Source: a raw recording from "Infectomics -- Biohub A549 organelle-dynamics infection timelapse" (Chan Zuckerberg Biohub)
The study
The archive films live A549 human lung adenocarcinoma cells carrying fluorescent reporters, in 3D over time on the Mantis label-free and light-sheet microscope, uninfected or infected with a flavivirus. With this marker there are 9 uninfected fields (well A2) and 45 dengue virus fields (MOI 5, five other wells).

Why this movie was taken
It is one uninfected control field, with no virus or vehicle added, for comparison with the dengue wells. Left: fluorescence, green = SEC61B (endoplasmic reticulum), magenta = pAL40 (viral infection reporter). From general knowledge, not the record, such sensors are anchored in the ER and move into the nucleus once cut by the viral protease. Right: label-free phase of the same field, one plane. 67 frames, 30 min apart, from 3 h to 36 h after the other wells were infected (taking the archive's hours post perturbation as the first frame); 0.227 µm per pixel. Fluorescence is a projection that may not span the full cell depth, shown at gamma 0.7 with fixed contrast; the brightest parts can saturate. Bleaching, drift and focus are uncorrected. Fields of one well may overlap. The movie was not chosen for any event.

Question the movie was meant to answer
Without virus, how do the cells, their ER marker and the reporter's level and location behave over this period?

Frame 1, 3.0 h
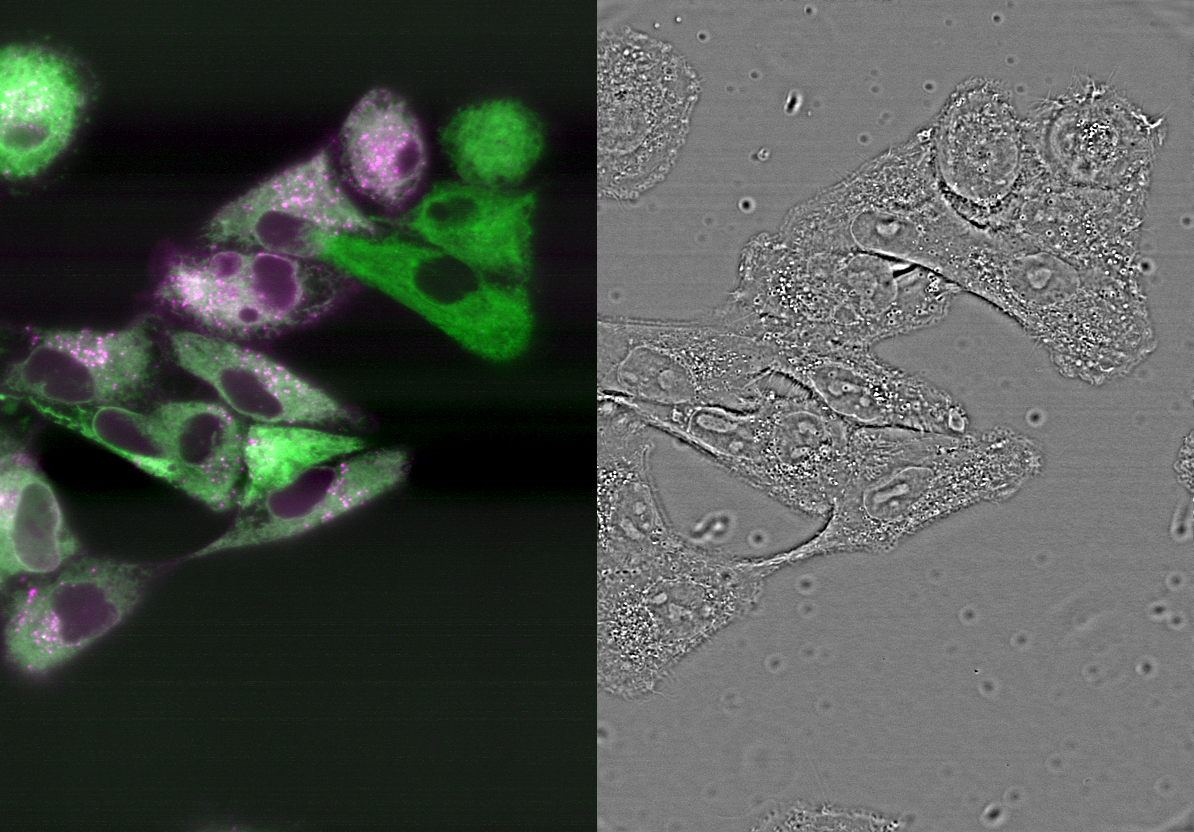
These A549 lung epithelial cells carry SEC61B, a membrane subunit of the translocon through which new secretory and membrane proteins enter the ER, so its signal maps that network and the nuclear envelope continuous with it. Most also express pAL40. If it follows the usual sensor design, it stays tethered to the ER until the viral protease cuts it and frees its fluorescent part to enter the nucleus. With no virus here, the field tests how stable that uncleaved state is while cells move, divide and age in culture.

The cells form a loose, subconfluent island, well spread with free edges, and one pair is linked by a thin process. SEC61B fills the cytoplasm and rims the nuclei. pAL40 overlaps it and also collects in puncta, often beside the nucleus, perhaps lysosomes or aggregates of overexpressed protein. Nuclei hold only a faint, even haze of reporter, which could be a small soluble pool or out-of-focus light, so nothing suggests cleavage. Expression is uneven: several cells at one end of the island have SEC61B but almost no pAL40, so they cannot report. One strong expressor has a lobed nucleus beside two smaller round compartments, probably micronuclei, a common sign of past missegregation in cancer lines.

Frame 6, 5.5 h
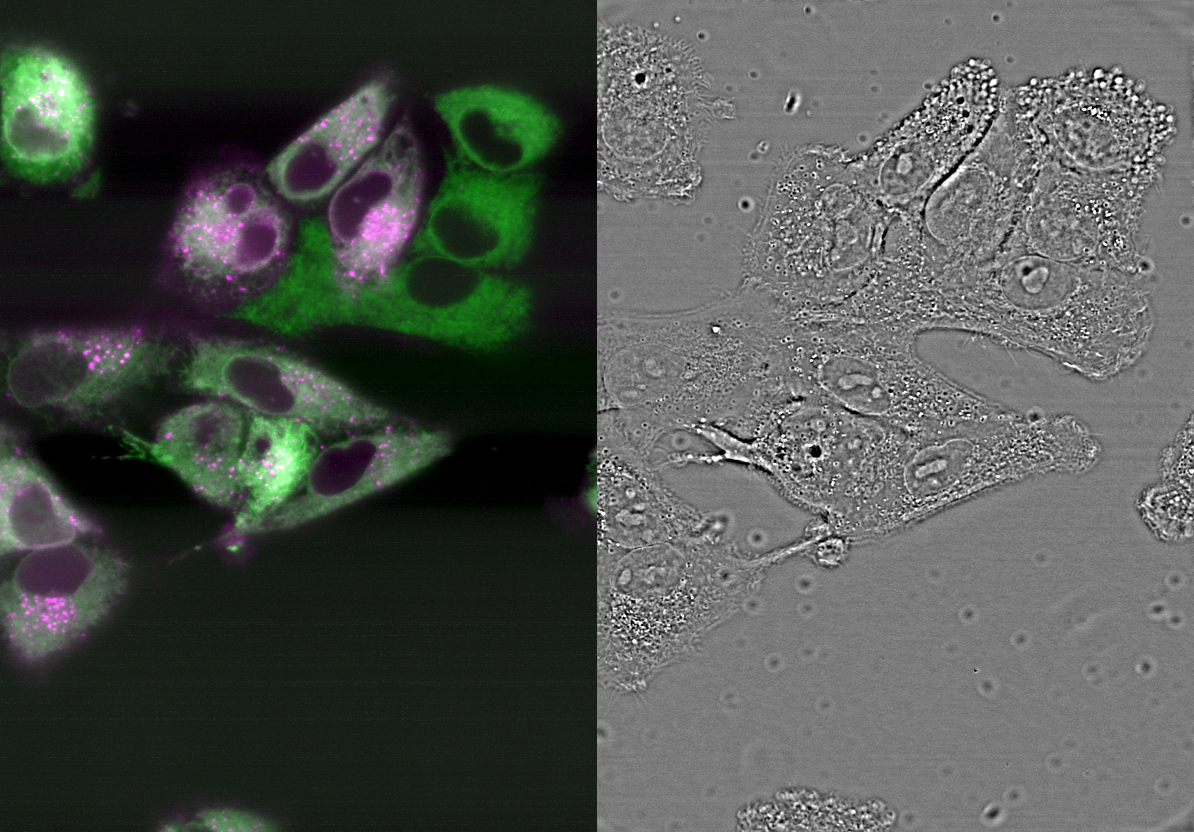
The uninfected cells are exchanging neighbours and respreading while the reporter stays uncleaved. The rounded SEC61B-only cell at the island's edge flattens, exposing its nucleus. The rounded pAL40 cell beside it elongates and wedges between neighbours. Margins bleb and smooth again within 30 minutes, probably actomyosin contraction briefly detaching membrane from cortex, so this blebbing need not mean death.

In the lower group, the bright SEC61B sliver loses its visible nucleus by 4.5 h, after its envelope folds into small loops, and draws back into forked, probably retracting fibres. A small nuclear void then appears in the bright patch across the adjacent cell. These may be two ends of one cell, its nucleus squeezing over or under that neighbour, though overlap in projection could mislead.

pAL40 puncta gather beside the nucleus in several cells, fitting microtubule-based transport of lysosomes or similar organelles. Nuclei show no sustained reporter gain; the stronger haze in the lobed-nucleus cell probably comes from its bright surrounding cytoplasm.

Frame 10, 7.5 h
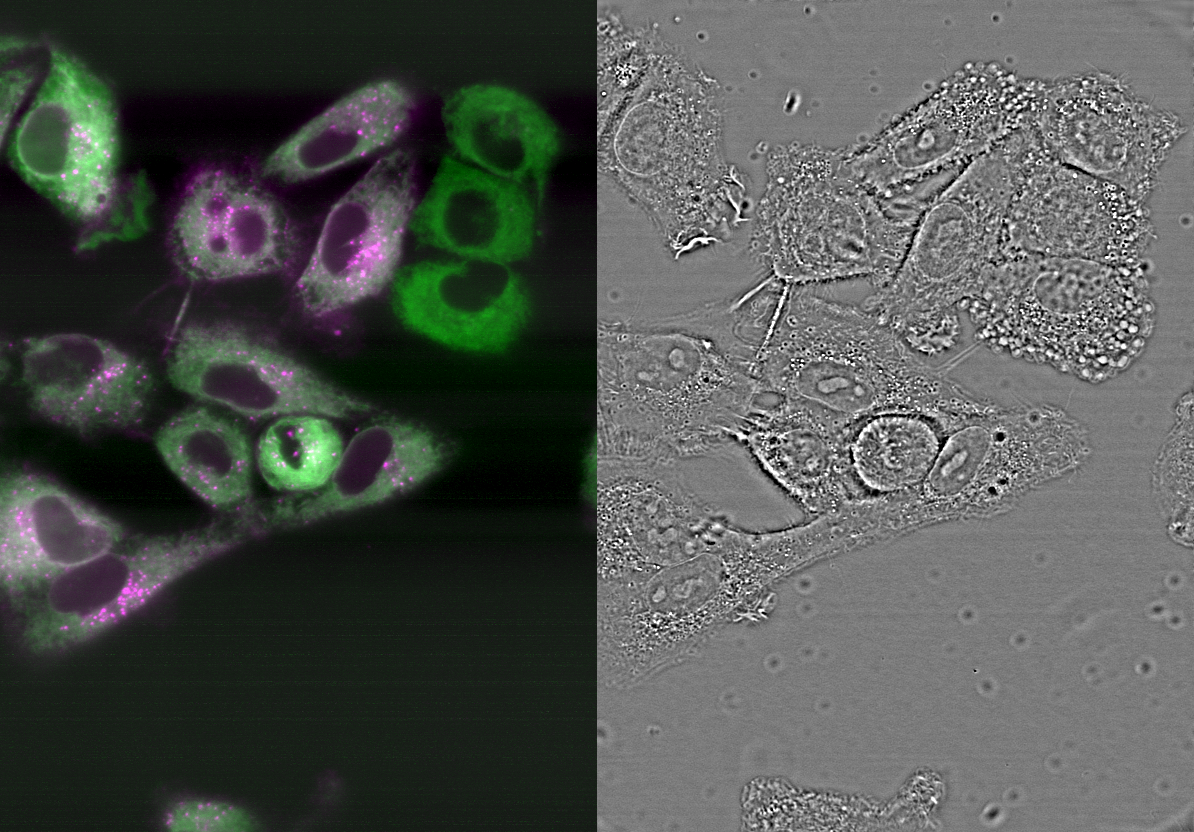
The bright SEC61B cell in the lower group has finished crossing its neighbour and now appears to be in mitosis. Its nuclear void enlarges to full size by 6.0 h as the forked fibres on the far side shrink away, which supports the earlier idea that both ends belonged to one cell. It still has a rimmed nucleus at 7.0 h. By 7.5 h it is a tight sphere, and its ER surrounds a narrow, irregular slit, probably aligned or aligning chromosomes after envelope breakdown; the DNA itself is unlabelled. While the envelope is open, nuclear entry of reporter cannot be judged in this cell.

Elsewhere contacts turn over. The lowest SEC61B-only cell retracts its broad sheet between 6.0 and 6.5 h, becoming compact and blebbed. The lobed-nucleus cell reaches toward the lower group, then withdraws by 7.5 h, leaving taut, probably retraction, fibres, one containing ER. A cell at the lower edge extends along the group. Interphase nuclei still show no sustained reporter gain.

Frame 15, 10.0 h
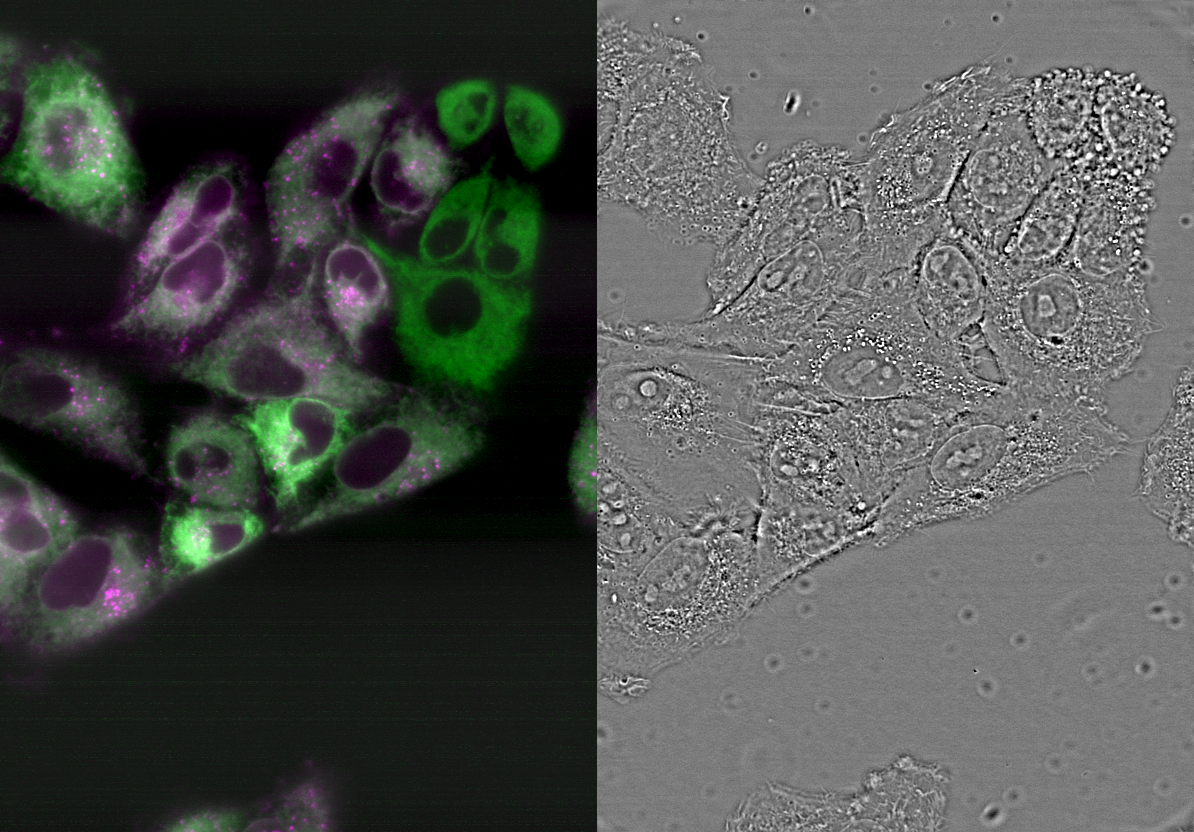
A cluster of divisions passes through the island, showing that these uninfected cells are cycling actively. The bright SEC61B cell has split by 8.0 h, confirming the earlier mitosis call. The lobed-nucleus cell and the middle SEC61B-only cell are round at 8.0 h and paired daughters by 8.5 h. The elongated pAL40 cell loses its smooth nuclear outline at 8.5 h and has divided by 9.0 h, and the top SEC61B-only cell rounds at 9.0 h and divides by 9.5 h. The lobed-nucleus cell's withdrawal at 7.5 h was therefore probably early mitotic rounding. Shared plating history or ancestry might explain the clustering.

SEC61B rims the new nuclei within about 30–60 minutes, as ER membranes rebuild the envelope. The lobed-nucleus cell's daughters again have lobed or divided nuclei, so the abnormality persists through division.

Mitosis also tests the reporter: after envelopes reform, pAL40 stays mostly cytoplasmic, as expected if it remains uncleaved and membrane-tethered.

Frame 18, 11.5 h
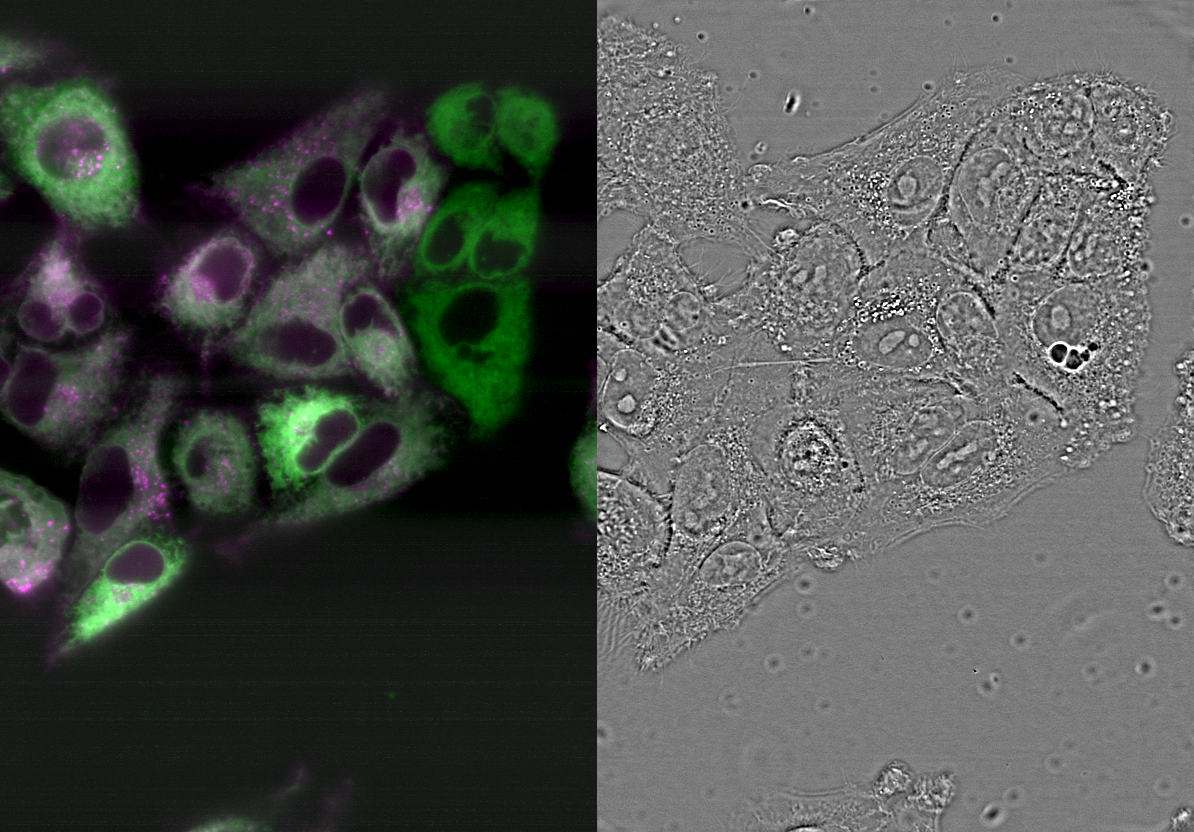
Post-mitotic daughters are separating and respreading, and the new cells behave independently. The lobed-nucleus cell's daughters stay together until 10.5 h. By 11.0 h one has pulled about a cell width away, compact and blebbed, with taut fibres behind it. It respreads by 11.5 h with a nucleus of two round lobes, while its sister's nucleus, notched at 10.0 h, looks oval, so the lobing can smooth out or be hidden by viewing angle. The lower bright SEC61B daughter migrates along the free edge, and its sister extends, then withdraws, a tail toward it as its own nucleus constricts. The top SEC61B-only daughters first look smooth at 11.5 h, about two hours after dividing.

In a SEC61B-only cell, dark compartments accumulate beside the nucleus from 10.5 h, probably fluid-filled vacuoles. Its ER and envelope stay intact, so this is not obvious death. A cell at the field's margin rounds around an irregular void, possibly entering mitosis.

pAL40 remains mainly cytoplasmic. Puncta over one upper nucleus are probably perinuclear organelles above or below it, not cleaved reporter.

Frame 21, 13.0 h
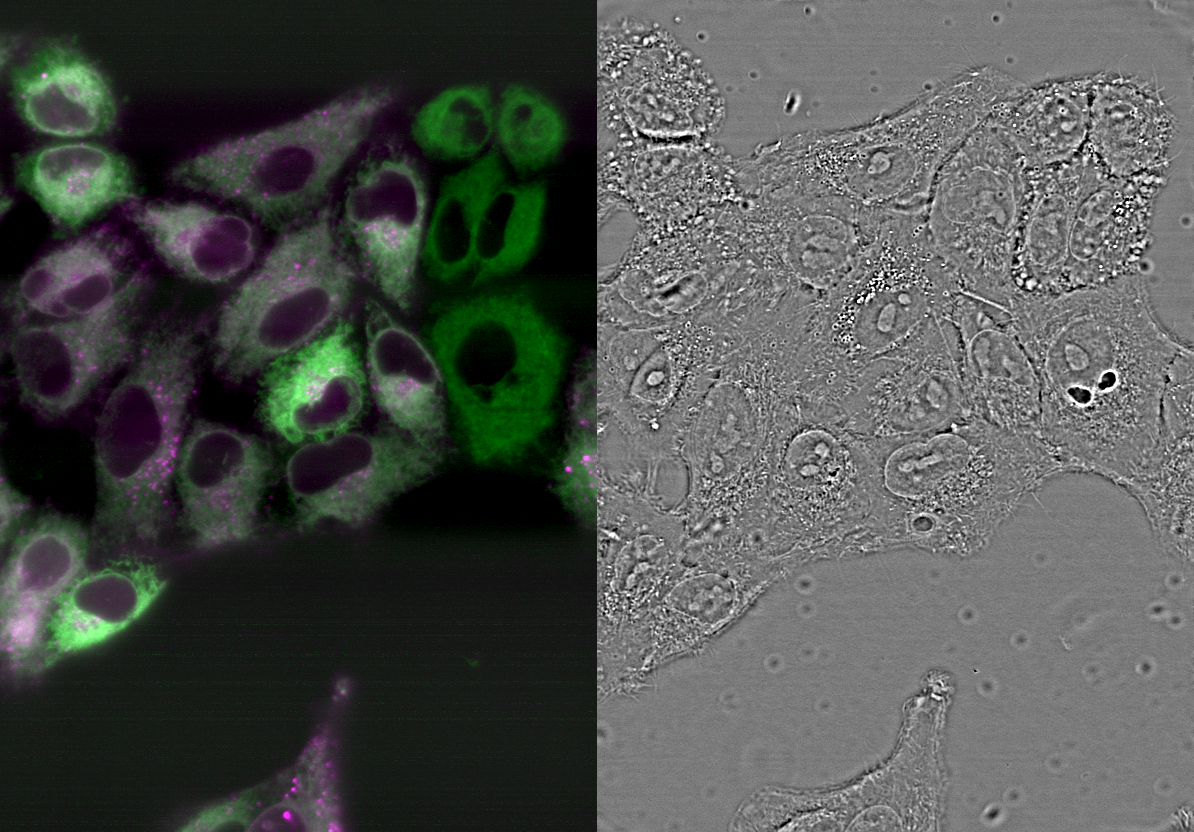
Divisions continue in the uninfected island, and pAL40 stays mainly cytoplasmic. The upper cell with puncta over its nucleus is a sphere with no clear nuclear outline at 12.0 h, has split by 12.5 h, and its daughters have SEC61B-rimmed nuclei by 13.0 h. Those puncta may therefore have been organelles gathering as it prepared to divide. The rounded margin cell becomes ragged at 12.0 h, then shows a nucleus in a flatter cell at 12.5 h. It probably divided, though the split is not clearly seen.

The vacuolated SEC61B-only cell spreads and meets a neighbour arriving from outside the island. Its dark compartments shrink, further arguing against death. The contact leaves a smooth concave free edge, probably under actomyosin tension.

The second daughter of the lobed-nucleus cell, oval at 11.5 h, is clearly lobed at 12.0 h, nearly oval at 12.5 h and lobed again at 13.0 h. Both daughters therefore inherit the irregularity, but how much of it shows changes within half an hour. The top SEC61B-only daughters bleb again from 12.0 h, so their cortex has not settled.

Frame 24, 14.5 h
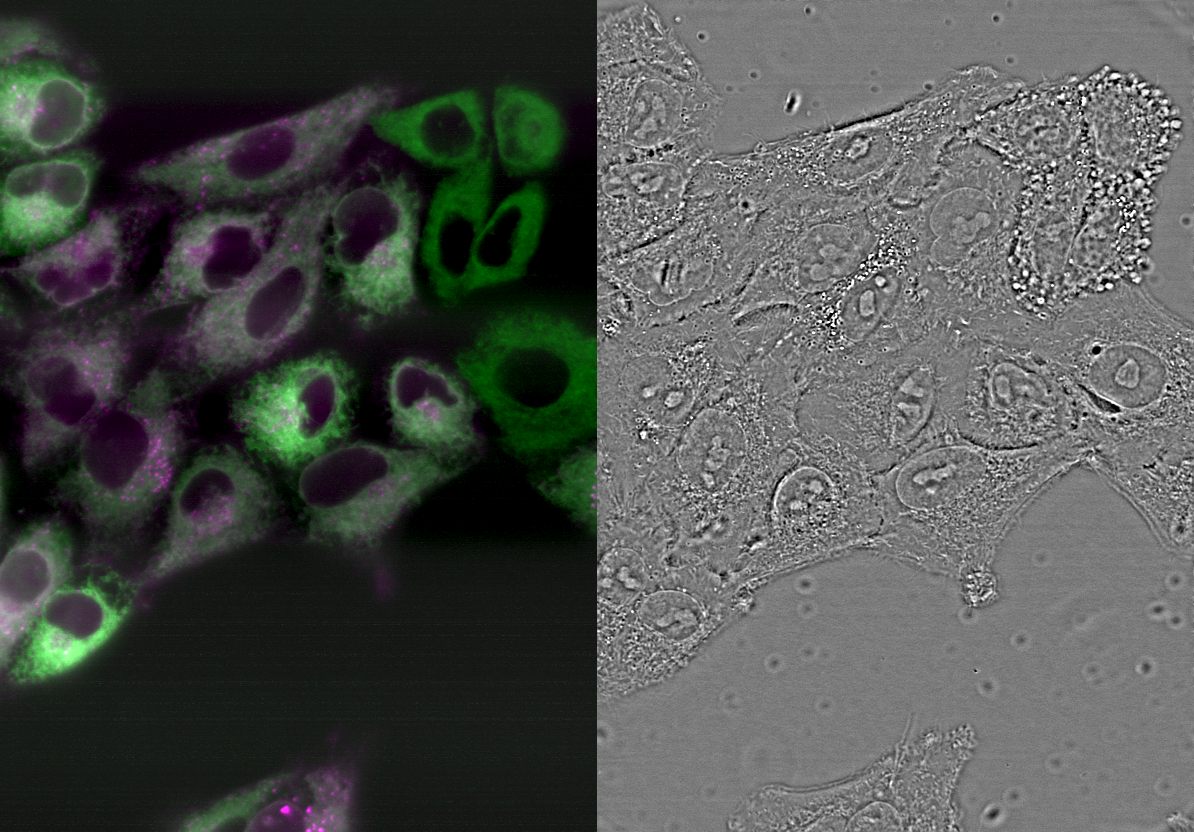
No new division is evident, and the uninfected cells are mainly moving, contracting and respreading. The bright SEC61B cell inside the island spreads after 13.0 h, its ER fanning into a fine peripheral network by 14.0 h, while the pAL40 neighbour beside it shortens and its nucleus becomes deeply indented. The isolated lower cell draws back its long point by 13.5 h. In contrast, the island's free margin pushes a short tail outward by 13.5 h, with a ruffling tip that holds pAL40 but little SEC61B. Its advance and ruffling fit an active, probably actin-driven protrusion into which the ER has not yet followed.

One daughter of the lobed-nucleus cell has a smooth, elongated nucleus when stretched at 13.5 h, then a crumpled one as it compacts. The inherited lobing therefore varies with cell shape or viewing angle.

The four SEC61B-only cells at the upper edge bleb more heavily yet keep intact nuclei and ER, so cortical contractility fits better than death. pAL40 puncta in one lower cell condense into a crescent beside its nucleus, but no nucleus gains sustained reporter.

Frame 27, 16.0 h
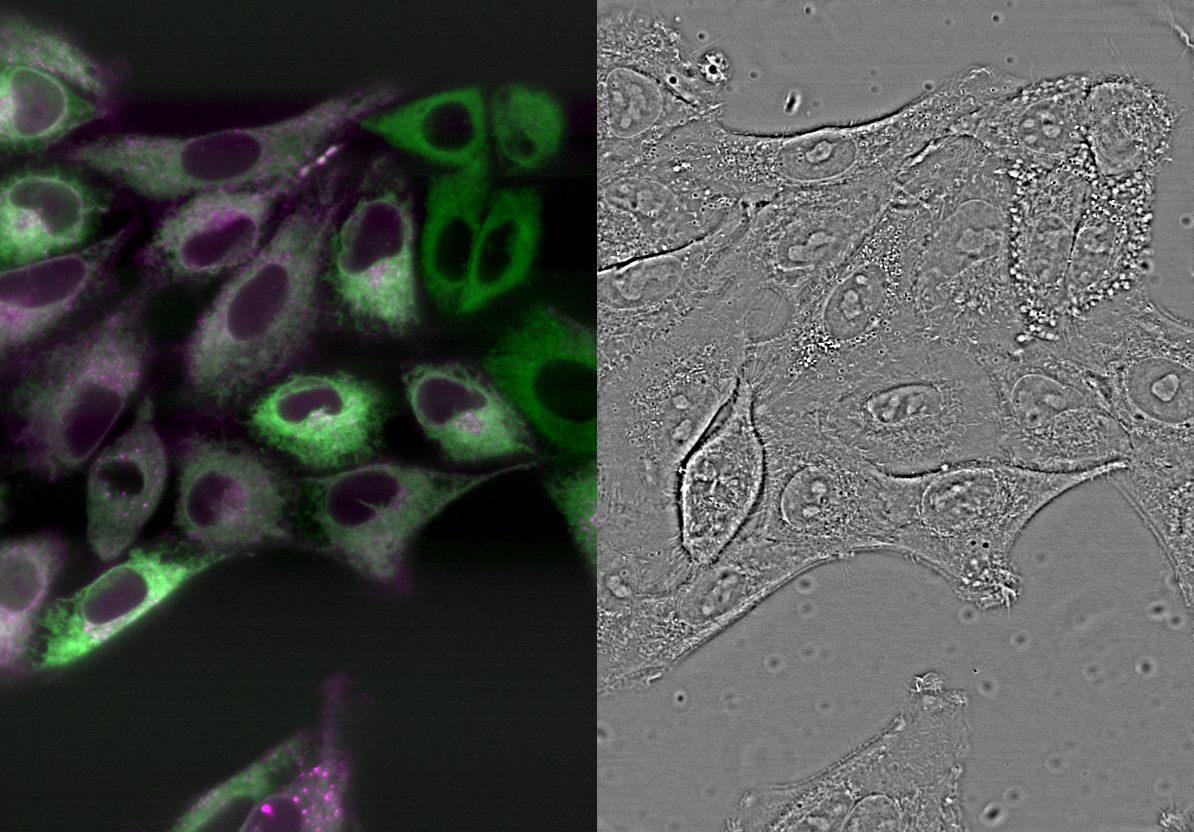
One pAL40 cell in the lower island is probably entering mitosis. Its large nucleus is still rimmed at 15.5 h, though indented. By 16.0 h the cell has drawn into a thick spindle shape, its ER surrounding a smaller, ragged void without a clear envelope, which fits prometaphase; division itself is not yet seen. Its pAL40 puncta spread from a tight perinuclear cluster before this rounding, so gathering over the nucleus, as suggested for an earlier divider, is not a general prelude.

Interphase nuclei also deform. The bright interior SEC61B cell's nucleus folds, then becomes kidney-shaped around a notch holding ER and pAL40 puncta, perhaps near the centrosome. In an upper cell, a crumpled nucleus smooths as the cell elongates, again linking nuclear form to spreading.

The ruffling tail at the free margin broadens and gains ER, as expected when an active protrusion matures. At 16.0 h a thin SEC61B-lined line also cuts into this cell's nucleus, a new envelope fold. Blebbing eases in the top SEC61B-only cells but persists in the lower pair. Reporter stays mainly cytoplasmic.

